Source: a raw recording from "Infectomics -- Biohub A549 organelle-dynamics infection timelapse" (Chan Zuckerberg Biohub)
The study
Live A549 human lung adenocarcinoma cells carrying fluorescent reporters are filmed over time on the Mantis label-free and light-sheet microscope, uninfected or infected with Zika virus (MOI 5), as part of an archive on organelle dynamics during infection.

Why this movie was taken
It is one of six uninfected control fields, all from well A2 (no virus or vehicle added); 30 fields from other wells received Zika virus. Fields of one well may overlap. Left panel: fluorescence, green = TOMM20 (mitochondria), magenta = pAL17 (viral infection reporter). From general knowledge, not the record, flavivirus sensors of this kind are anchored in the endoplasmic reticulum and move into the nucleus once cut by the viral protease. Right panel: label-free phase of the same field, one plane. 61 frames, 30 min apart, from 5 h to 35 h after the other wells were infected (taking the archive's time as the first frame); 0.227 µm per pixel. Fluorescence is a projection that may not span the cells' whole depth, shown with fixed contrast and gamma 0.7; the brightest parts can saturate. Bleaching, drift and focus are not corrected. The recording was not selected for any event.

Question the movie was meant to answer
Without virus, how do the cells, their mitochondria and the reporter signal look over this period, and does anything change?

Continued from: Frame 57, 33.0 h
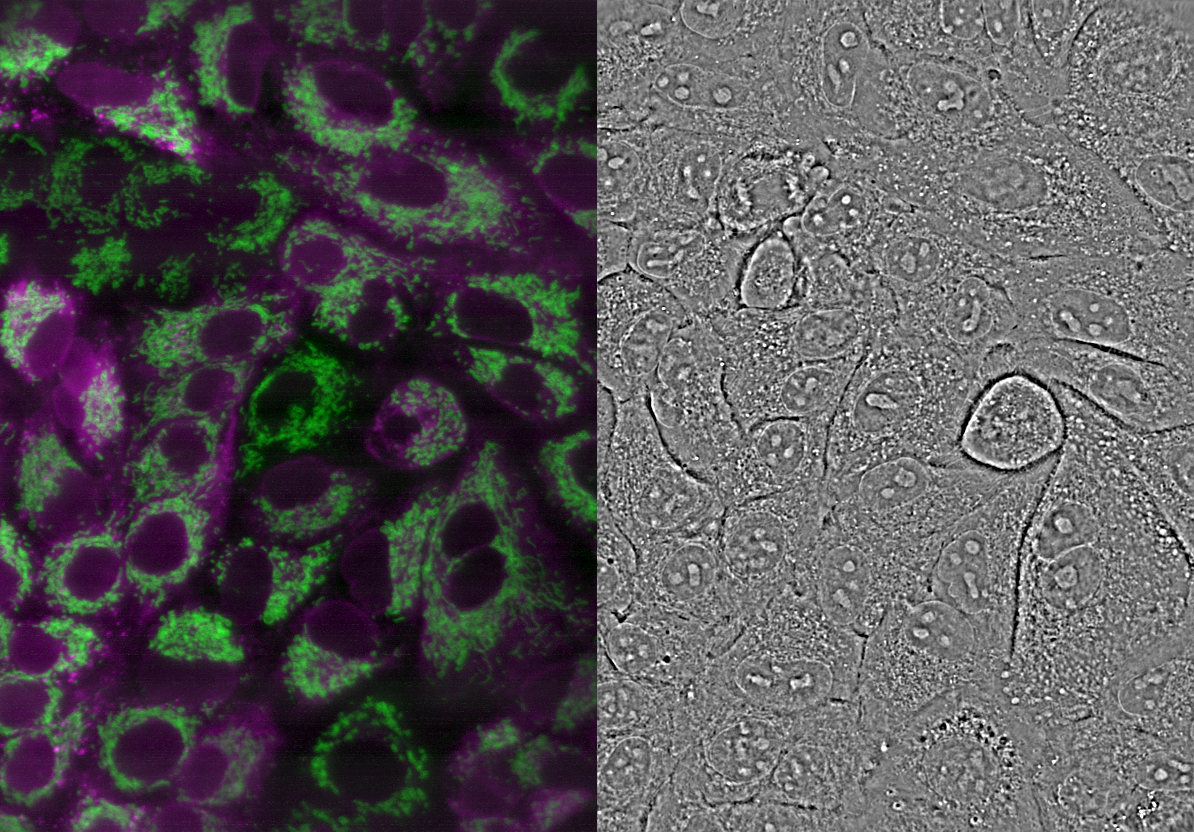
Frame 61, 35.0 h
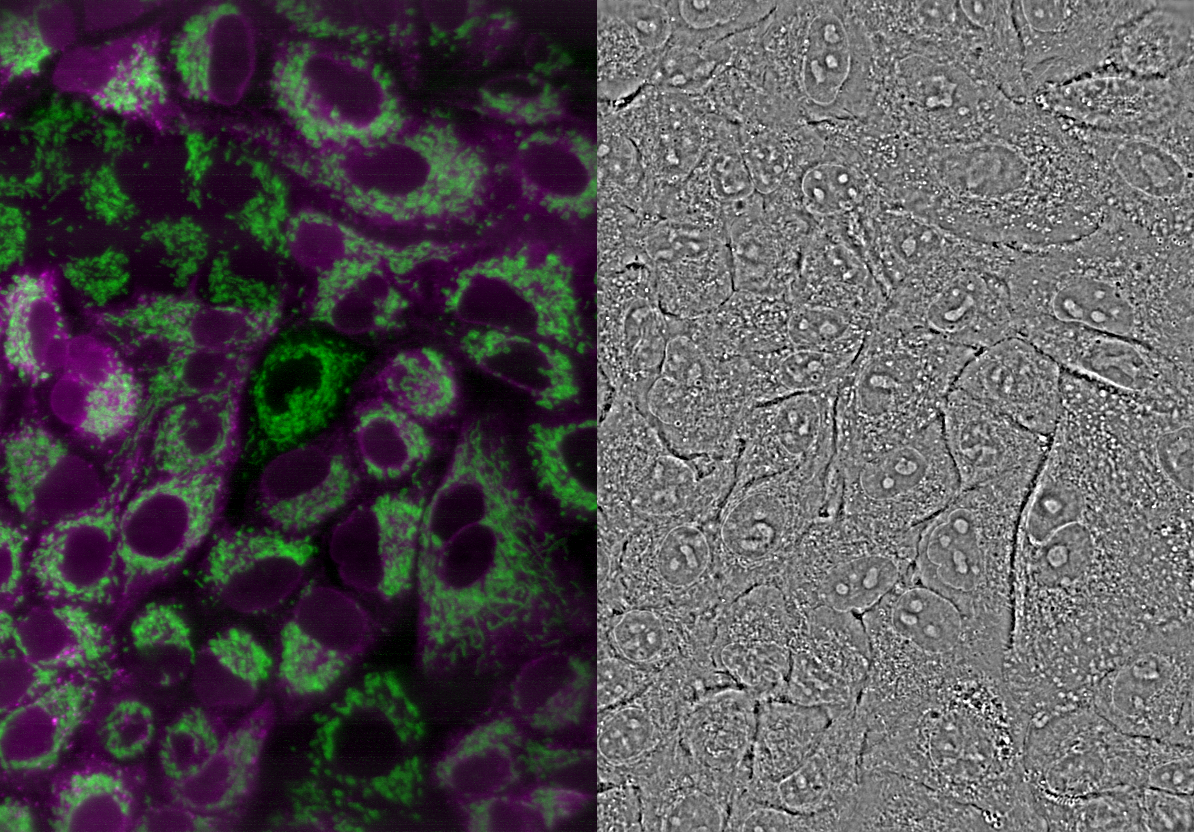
The layer ends the recording in another burst of mitosis, although it is nearly continuous. The two pAL17-poor divisions finish separately. By 33.5 h the lower sphere has become two thick cells lying side by side, and the upper anaphase cell has flattened into two daughters; nucleoli return in the upper pair by 34.0 h and in the lower pair by about 34.5 h. All four stay reporter-negative, with mitochondria gathered into separate clumps.

The cell right of the central pAL17-poor cell is furrowed and blebbed at 33.5 h and two cells by 34.0 h; by 35.0 h the lower daughter has a smooth pAL17-positive nucleus ringed by mitochondria, while its sister's network still lies over the nuclear area. Below, a cell draws in at 34.0 h with its mitochondria arched, and has divided by 34.5 h. Its lower neighbour, intact at 34.0 h, is a sphere at 34.5 h and two small cells by 35.0 h. A top-right cell rounds at 34.5 h and probably divides.

The binucleate and granule-laden cells persist. Without virus, mitochondria remain largely filamentous apart from local beading and mitotic rearrangement, and lasting nuclear pAL17 gain is not evident.

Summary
Uninfected A549 cells grow, crawl and divide until a subconfluent layer becomes nearly continuous, and their mitochondria rearrange with each change of cell shape. At 5.0 h, cells with free, ruffled edges carry mostly filamentous TOMM20 networks around their nuclei. These networks shift reversibly between rings, one-sided masses and long tails, probably through microtubule transport and nuclear repositioning. Divisions begin at about 7 h, come in a burst at 15.0–16.0 h, and recur until 35.0 h, with a second burst at 33.0–35.0 h. A pAL17-poor daughter born at about 15.5 h divides again at 33.0 h, a cycle of roughly 17.5 h. A dividing cell rounds or draws in, disperses its mitochondria and loses its even nuclear pAL17. Both daughters inherit mitochondria, and in reporter-positive cells smooth nuclear signal usually returns within about an hour. Mitosis briefly opens gaps, but spreading neighbours have closed most of them by 21.5 h. Later, cells are smaller and tightly packed, yet still divide. The pAL17-poor cells stay reporter-negative through two rounds of division.

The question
The movie answers this for one field. Without virus, cells remain viable and cycling, with no clear death. Mitochondria stay largely filamentous, and lasting nuclear gain of pAL17 is not evident (compare 5.0, 21.5 and 35.0 h). Nuclear reporter is nevertheless present from the start and leaves and returns at mitosis (11.0 and 16.0 h), so its presence alone cannot indicate infection. Things do change: density rises, mean pAL17 signal falls by about 40%, in nuclei as well as cytoplasm and puncta, and some late networks look shorter and less sharp. Two other control fields of this well also lose pAL17. In one infected field, by contrast, the brightest smooth, nucleus-like areas roughly double between 11 and 29 h (0.40 to 0.80 on the display scale) while here they fall (0.39 to 0.25); a second infected field has bright nuclei but a much weaker shift. A rise over time in a cell's nuclear signal is therefore more telling than its level. Dilution, turnover, bleaching, focus or thicker cells could explain the decline here. Fields of one well are not independent, so this cannot set thresholds.

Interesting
First, nuclear pAL17 disappears at mitosis and refills quickly. In one dividing cell it fell to about 40% of its earlier level by 10.5 h and was back in full in one daughter by 11.5 h. This suggests a soluble or cleaved-like pool that re-enters the nucleus; I am confident of the cycle, less of its cause. In a published ER-anchored sensor with a nuclear localization signal, translocation was not seen in uninfected U2OS cells (PMC9640912), so this baseline may depend on construct or cell line. A protease-site mutant, immunoblotting and a nuclear-envelope marker with faster imaging would test it.

Second, the large binucleate cell keeps two nuclei and long mitochondrial filaments throughout without dividing, while another cell in the field completes a cycle in about 17.5 h. It may be arrested after failed cytokinesis, since blocking cytokinesis in A549 cells activates p53 through the PIDDosome (PMC5287111), or simply cycle slowly. I am fairly sure that it is binucleate and does not divide, but arrest is a guess from one cell. A FUCCI reporter, DNA content and p53/p21 staining across many such cells would test it.

Third, a pAL17-poor cell near the lower edge carries dark perinuclear granules (20.5 h to 35.0 h) and its mitochondria look beaded. The beading is already there at 19.0–20.0 h, so the granules need not cause it. Lipid storage, vacuolation or mild stress could be involved, but the link is tentative. Lipid-droplet and lysosome dyes, a membrane-potential dye and a lower light dose would distinguish these.

